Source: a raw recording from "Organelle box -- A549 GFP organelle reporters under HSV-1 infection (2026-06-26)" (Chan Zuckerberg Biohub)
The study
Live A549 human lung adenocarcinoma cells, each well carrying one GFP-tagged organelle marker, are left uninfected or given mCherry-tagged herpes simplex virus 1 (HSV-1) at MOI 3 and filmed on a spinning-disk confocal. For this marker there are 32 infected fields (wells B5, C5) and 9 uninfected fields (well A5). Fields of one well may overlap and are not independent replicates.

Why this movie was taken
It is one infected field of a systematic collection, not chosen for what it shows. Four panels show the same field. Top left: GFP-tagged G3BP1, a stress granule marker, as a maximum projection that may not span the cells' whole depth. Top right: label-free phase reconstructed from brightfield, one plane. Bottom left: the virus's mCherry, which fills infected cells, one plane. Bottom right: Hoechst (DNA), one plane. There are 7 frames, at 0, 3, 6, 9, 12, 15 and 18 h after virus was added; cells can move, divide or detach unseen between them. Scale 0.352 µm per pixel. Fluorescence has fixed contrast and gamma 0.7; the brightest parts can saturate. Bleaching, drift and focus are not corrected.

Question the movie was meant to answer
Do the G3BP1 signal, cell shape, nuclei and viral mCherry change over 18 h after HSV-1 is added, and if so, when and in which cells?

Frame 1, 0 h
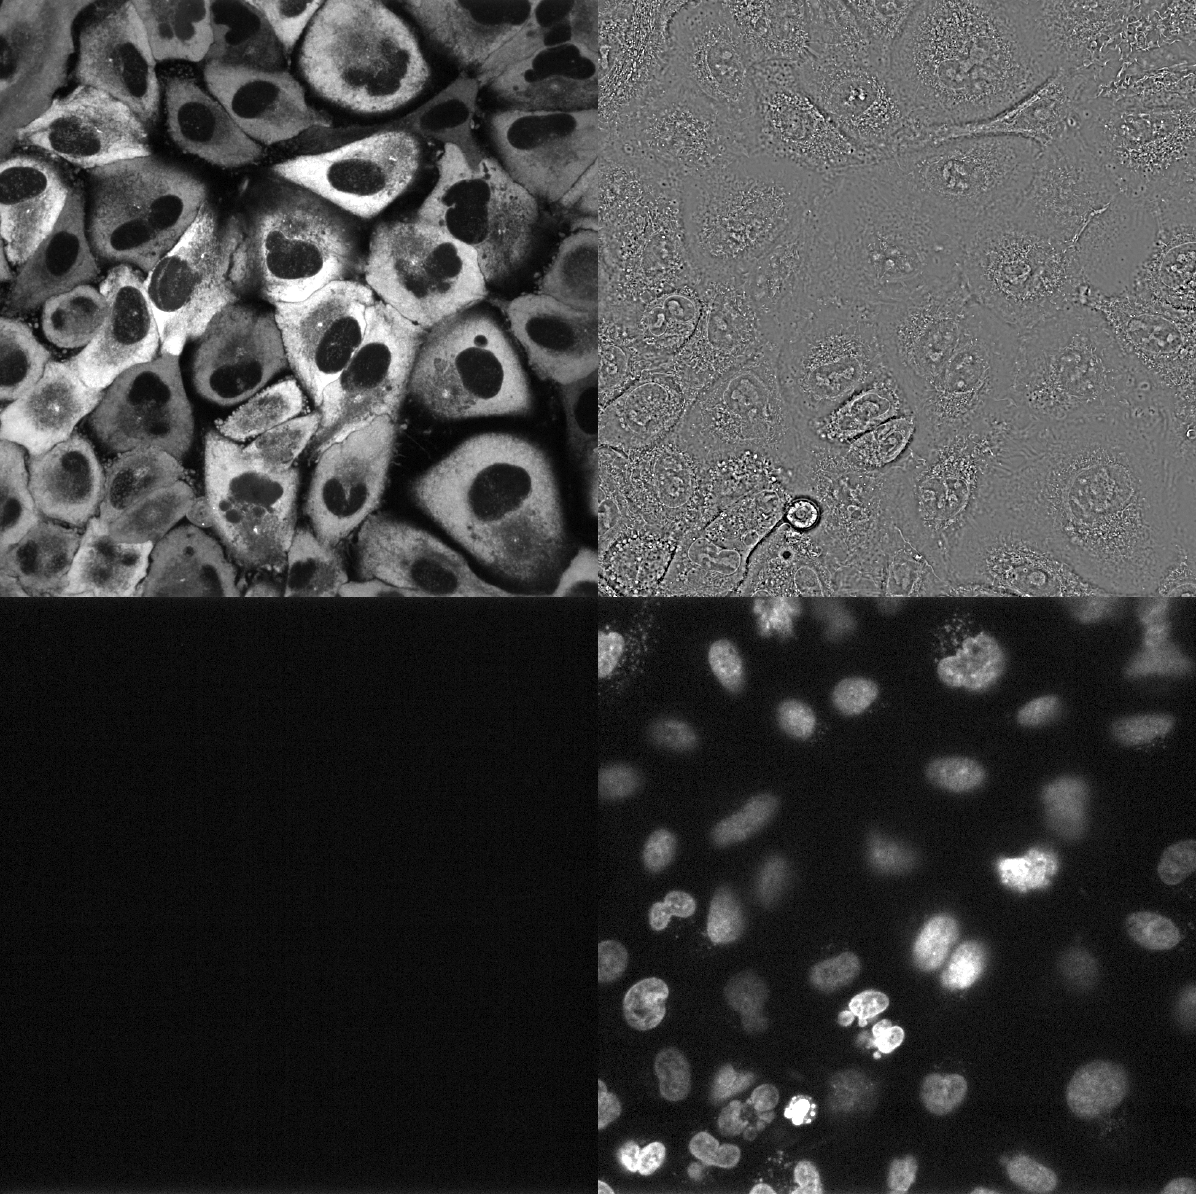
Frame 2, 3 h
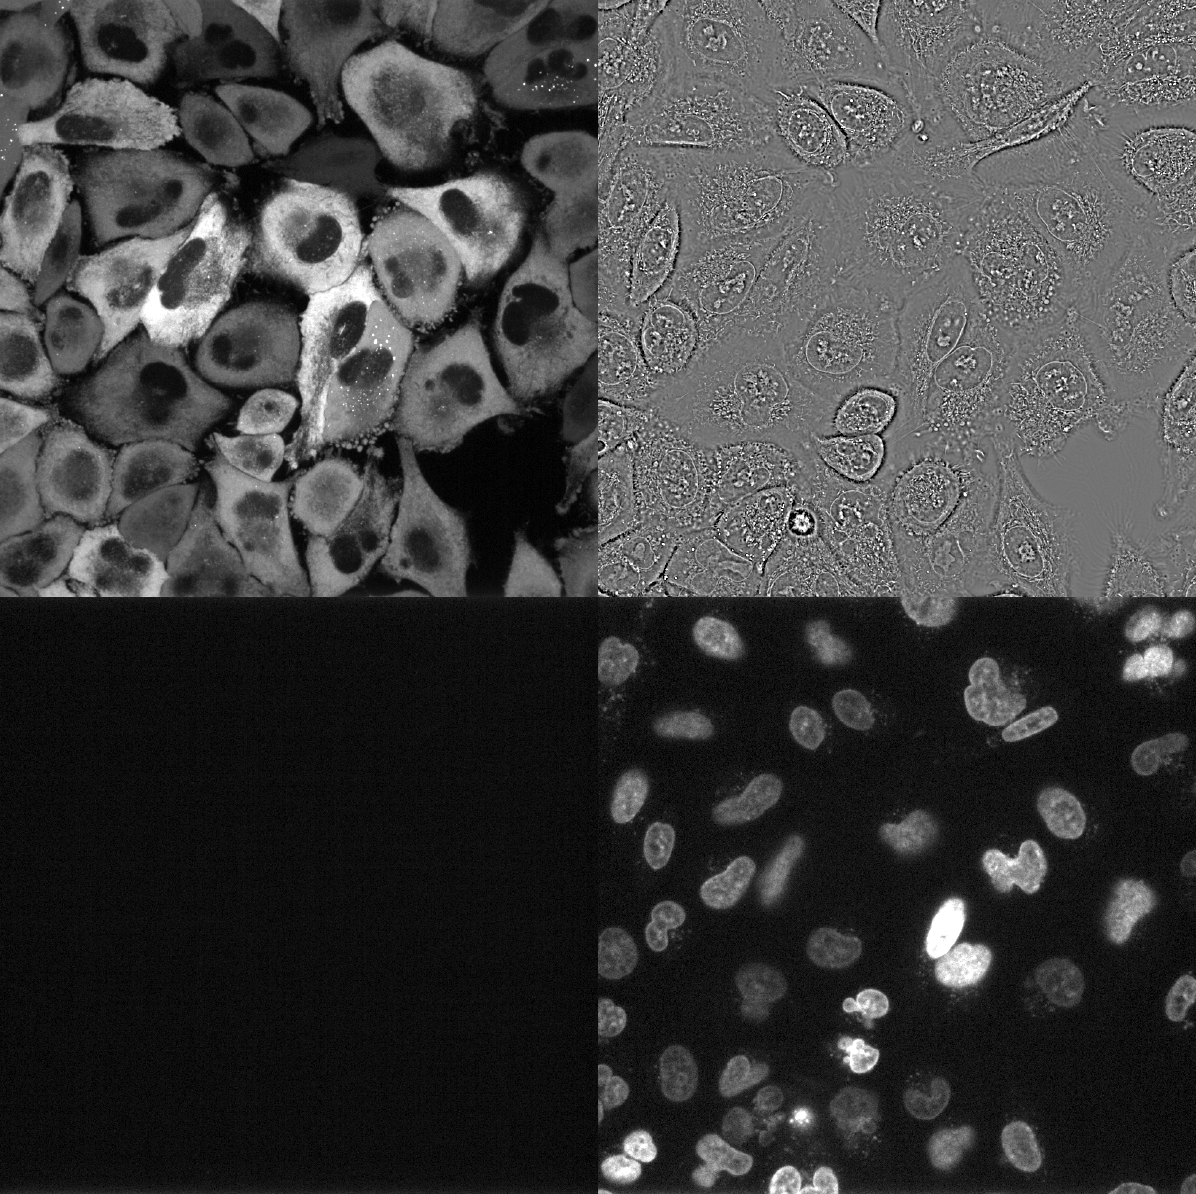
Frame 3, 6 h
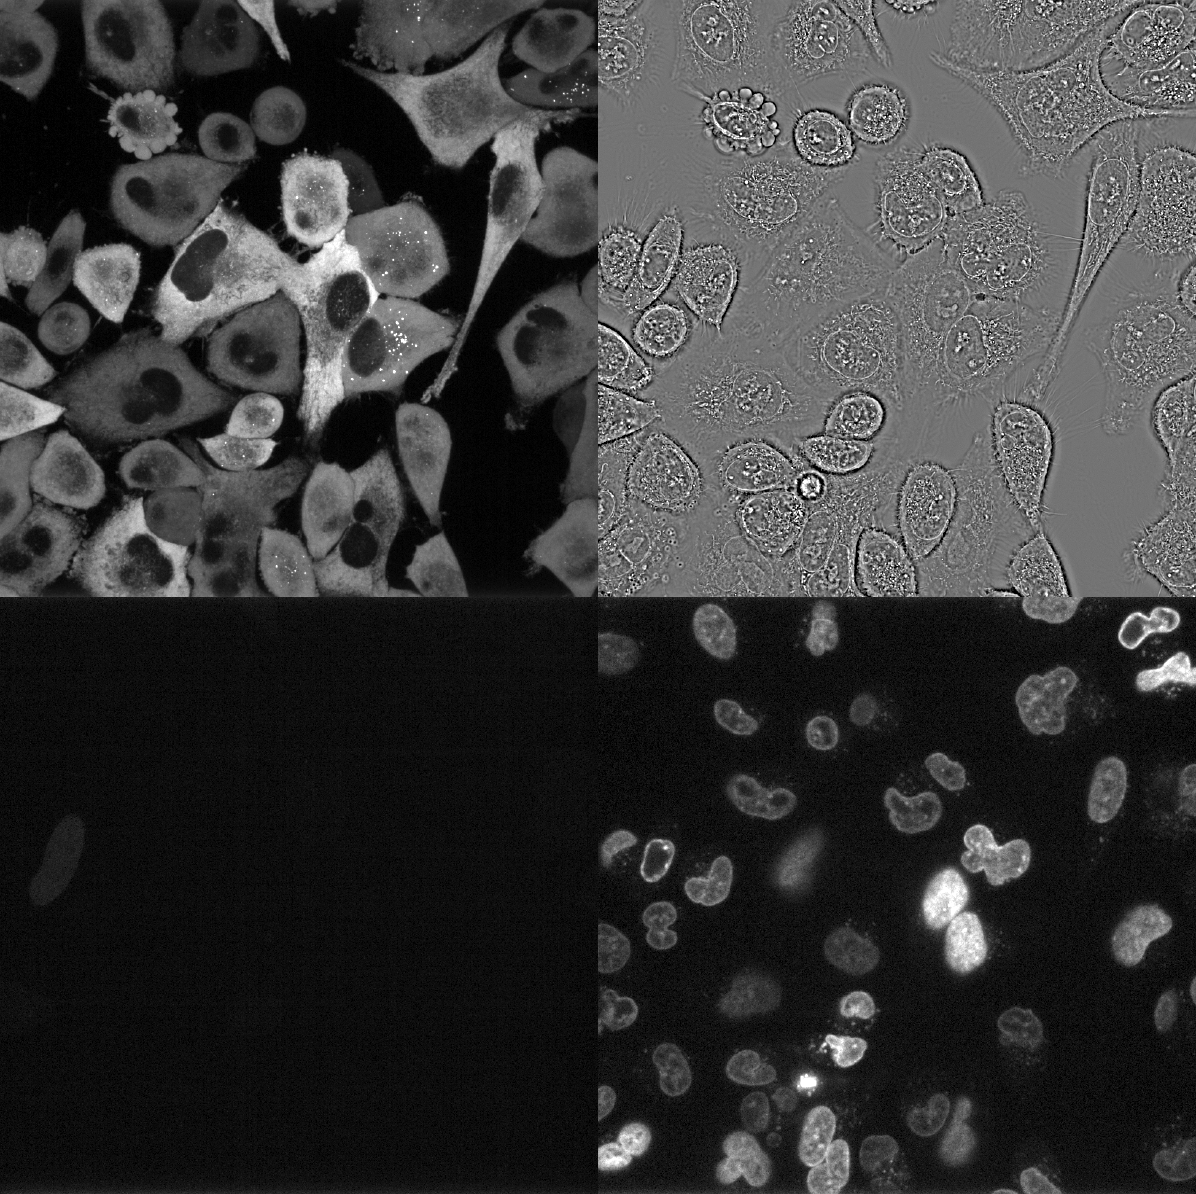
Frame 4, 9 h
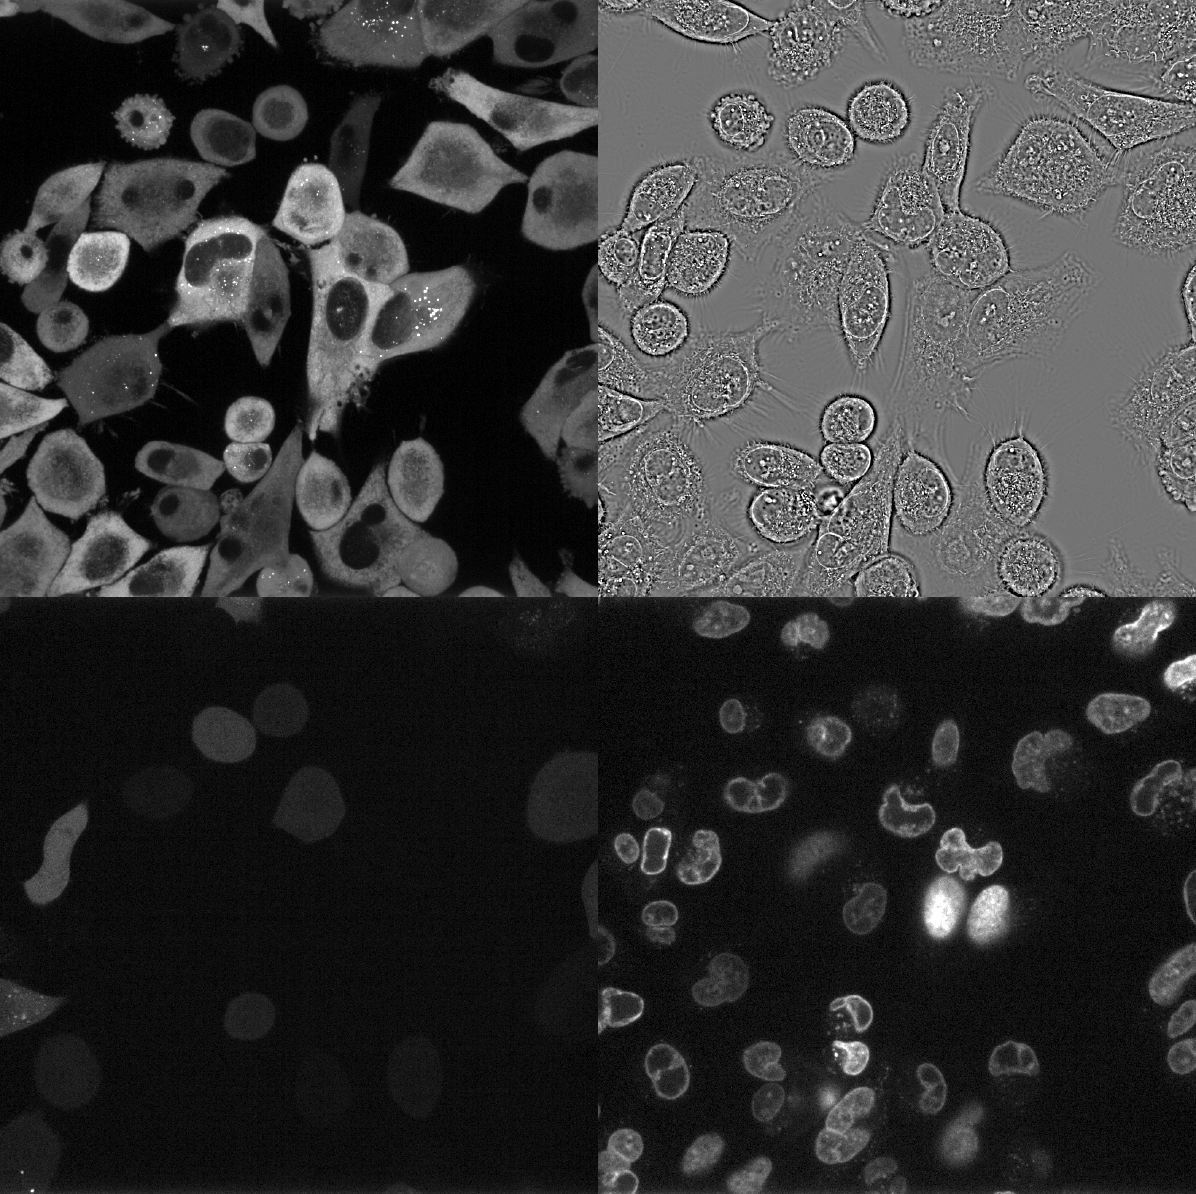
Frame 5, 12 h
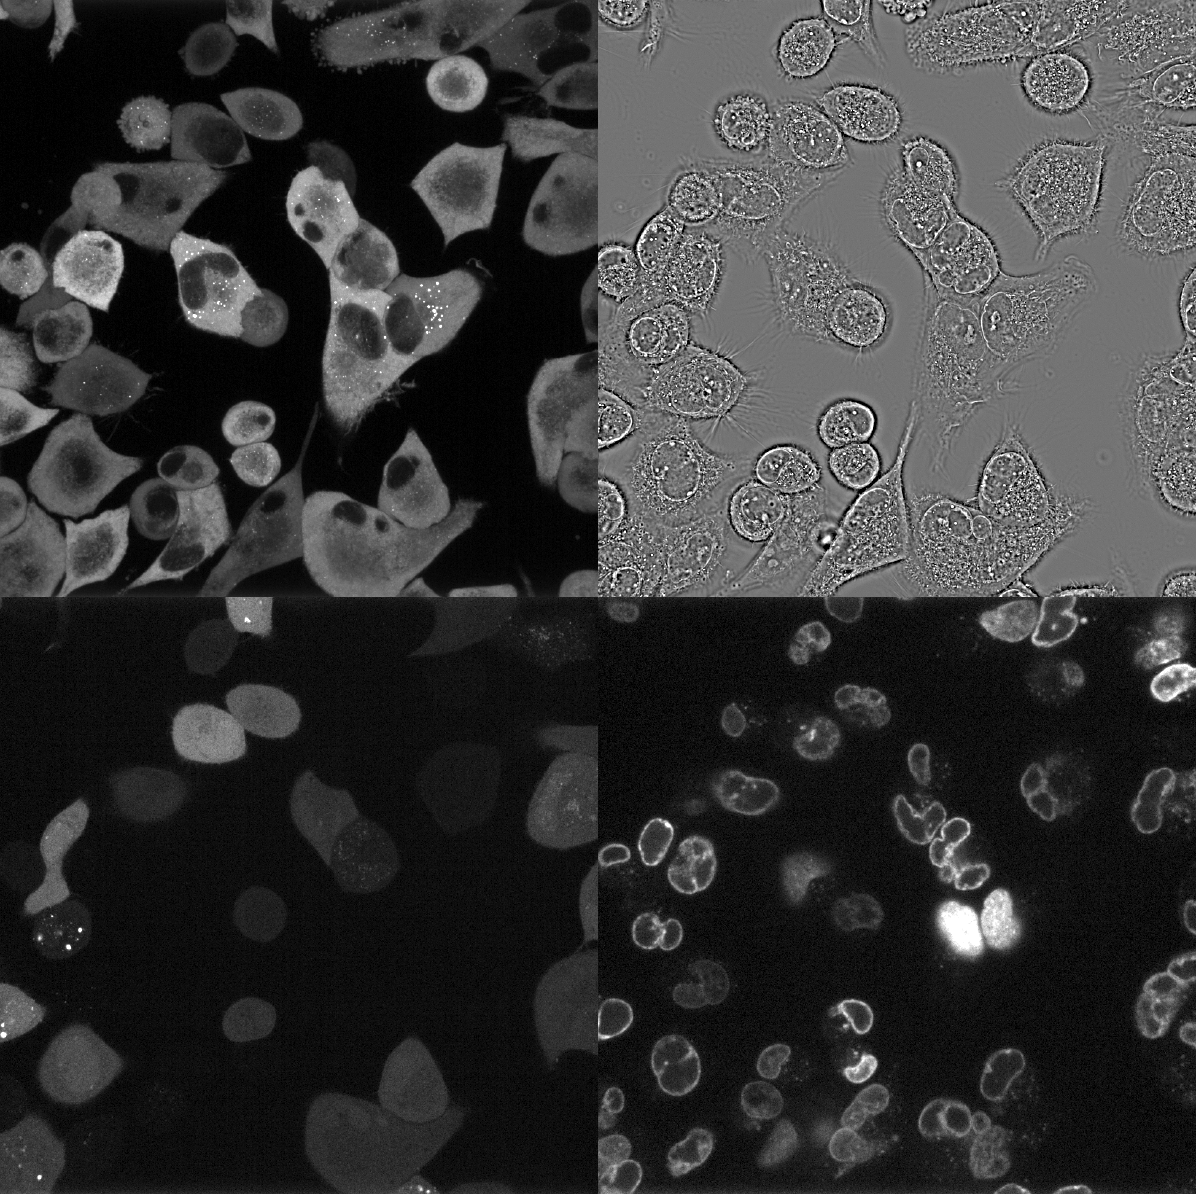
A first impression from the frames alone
Cells with little G3BP1 reporter seem to express the virus first, and the brightest G3BP1 cells last. Frames: the first clear mCherry cell (spindle, 6 h) and the strongest mCherry cells at 9-18 h are dim in G3BP1. Those in the upper pair are already dim at 6 h, before their mCherry is strong. The brightest G3BP1 cells at 0-6 h include the central pair and the bean-nucleus cell, which show mCherry only at 15-18 h or not at all. Exceptions exist: the rounded bright cell above the pair is faintly positive at 6 h. Known: raised G3BP1 can nucleate stress granules and support PKR activation, and G3BP1 assists DNA sensing by cGAS. Inference: reporter dose may set how permissive a cell is, so the marker itself might slow infection. Alternatively, early host shutoff lowers G3BP1 in infected cells, or neighbouring bright cells are a clone with another resistance trait.

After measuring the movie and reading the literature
Reporter brightness does not order virus onset
A few dim-reporter cells did light up with virus early and some bright ones late or never, but across four infected fields a cell's starting G3BP1 brightness did not detectably predict when its herpes virus signal appeared, although a modest effect cannot be ruled out.

The test the claim needs came out against it. If dim-reporter cells expressed the virus first, GFP at the start should order mCherry onset. In 103 tracked cells with 79 onsets from four infected fields it does not: z = +0.21, p = 0.79, with no field convincing. The confidence limits still allow about a two-fold effect either way. The causal tests, namely other GFP markers, titrated or knockout cells, and the other 28 infected fields, could not be run.

The cells the reader named are mostly real. The spindle cell and the upper pair were below median GFP at 0 h and among the early mCherry cells, while a central-pair cell and two other bright cells stayed near background to 18 h. The bean-nucleus cell was positive at 12 h, earlier than stated. The same field holds opposites: a cell at the 98th GFP percentile at 3 h was positive at 9 h, and dim cells 34 and 44 were negative at 12 h.

Some results lean the reader's way. With my first GFP measure, 20/45 dim against 7/42 bright cells were positive at 9 h, but this came mainly from one field and vanished at 12 h. That measure misses the cytoplasm of compact cells, and with cell pixels only the 9 h trend is weak and mixed in sign. In tracks without edge cells, 0 h GFP correlates negatively with mCherry level at 12 and 18 h (-0.25 and -0.35; same sign in each field). One untracked field is negative at 6 h. These concern level or a single subset; many comparisons were made and none shows delayed onset.

GFP falls over 18 h in all four infected fields and in neither of two control fields. mCherry-positive cells do not lose more than negatives, though negatives may be infected without visible mCherry. At 3 h brighter Hoechst and larger nuclei go with later mCherry more clearly than GFP does, but weakly at 0 h, so early infection or nuclear height may be read there. GFP is a maximum projection and mCherry one plane, so geometry could create or mask a correlation.

No paper accompanies the record. Nearest opened is PMC13431489, where G3BP1 loss raises HSV-1 titres; it makes the idea plausible but does not address reporter dose. Staggered mCherry onset is established (PMC5671993). Best reading: selected cells from a heterogeneous onset. Seen: the examples and the null onset test. Untested: any mechanism.

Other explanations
1. Reporter dose lowers permissiveness (about 10%). For: late-level leaning; G3BP1-knockout cells yield more HSV-1. Against: no onset effect in any field. The causal tests (titrated, knockout or unrelated-GFP cells, and the other 28 infected fields) cannot be run here. 
2. Host shutoff dims GFP in infected cells (about 5%). For: bright-end GFP falls from 97-122 to 58-70 over 18 h in four infected fields and is flat in two controls (105 to 106, 110 to 102). Against: mCherry-positive cells lose no more than negatives (log2 change 3 to 9 h -0.03, n 36, vs -0.35, n 90), and the named dim cells were below median at 0 h. Negatives may be infected without visible mCherry, so shutoff before mCherry is not excluded. 
3. Another cell trait (about 7%). At 3 h, higher Hoechst and larger nuclei go with later onset: z = -2.39, p = 0.002 and z = -1.57, p = 0.02 (129 cells); edge-excluded p = 0.025 and 0.007. At 0 h this is weaker (Hoechst p 0.08 and 0.18; area p 0.28 and 0.05), field_B_5_6 shows little, and hand-checked main tracks show no Hoechst effect. The central pair has the brightest nuclei. By 3 h this may already be early infection. 
4. Stress granules or a resistant clone (about 3%). Granule-bearing cells look late by eye, but my spot counter also called control cells positive, so untested; clonality is untestable here.

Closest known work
Nearest: PMC13431489 (opened, passages). HSV-1 at MOI 1 in HT1080 gives higher titres in G3BP1-knockout cells, linked to STING and interferon. Same: G3BP1 opposes HSV-1. Differs: bulk loss of function at 24 h, not graded tagged G3BP1 and single-cell onset. What is left as new here is only the untested question of reporter dose; my data give no positive result. 
PMC5671993 (opened, passages): HSV-1 mCherry onset varies by more than 3 h between cells at MOI 5. 
PMC10374626 (opened, passages): HSV-1 in HeLa, A549 and BJ; measured cell-state features could not resolve infection early, and a section is headed heterogeneity independent of cell cycle and size. No G3BP1 match in the passages returned. 
PMC6570482 (opened, passages): variable timing, abortive cells and a cell-cycle effect. 
PMC10901367 (abstract only): heterogeneous single-cell HSV-1 kinetics.

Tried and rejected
First GFP measure (ring median) falls off compact cells: below 10 while the cell itself is above 25 in 0/230 nuclei at 0 h, 2/247 at 3 h, 19/254 at 9 h, 31/240 at 18 h. So later GFP values and the GFP loss in a check are unreliable and were redone with cell pixels only; 0 h and 3 h baselines are little affected by that failure, but the measures also weight the cell differently. Subsets by link confidence, edge cells and baseline time gave r from -0.35 to +0.06. Three mCherry thresholds: p 0.039-0.064 at 9 h, none at 12 h. Stress-granule counter rejected. A check printed nothing and was rerun as 14; a check ended in an error and its last lines were redone in 22. No multiplicity correction. Projection: GFP is a maximum projection while mCherry and Hoechst are one plane, and 8-bit display with gamma was inverted approximately; height or focus differences could create or hide a correlation and cannot be removed.

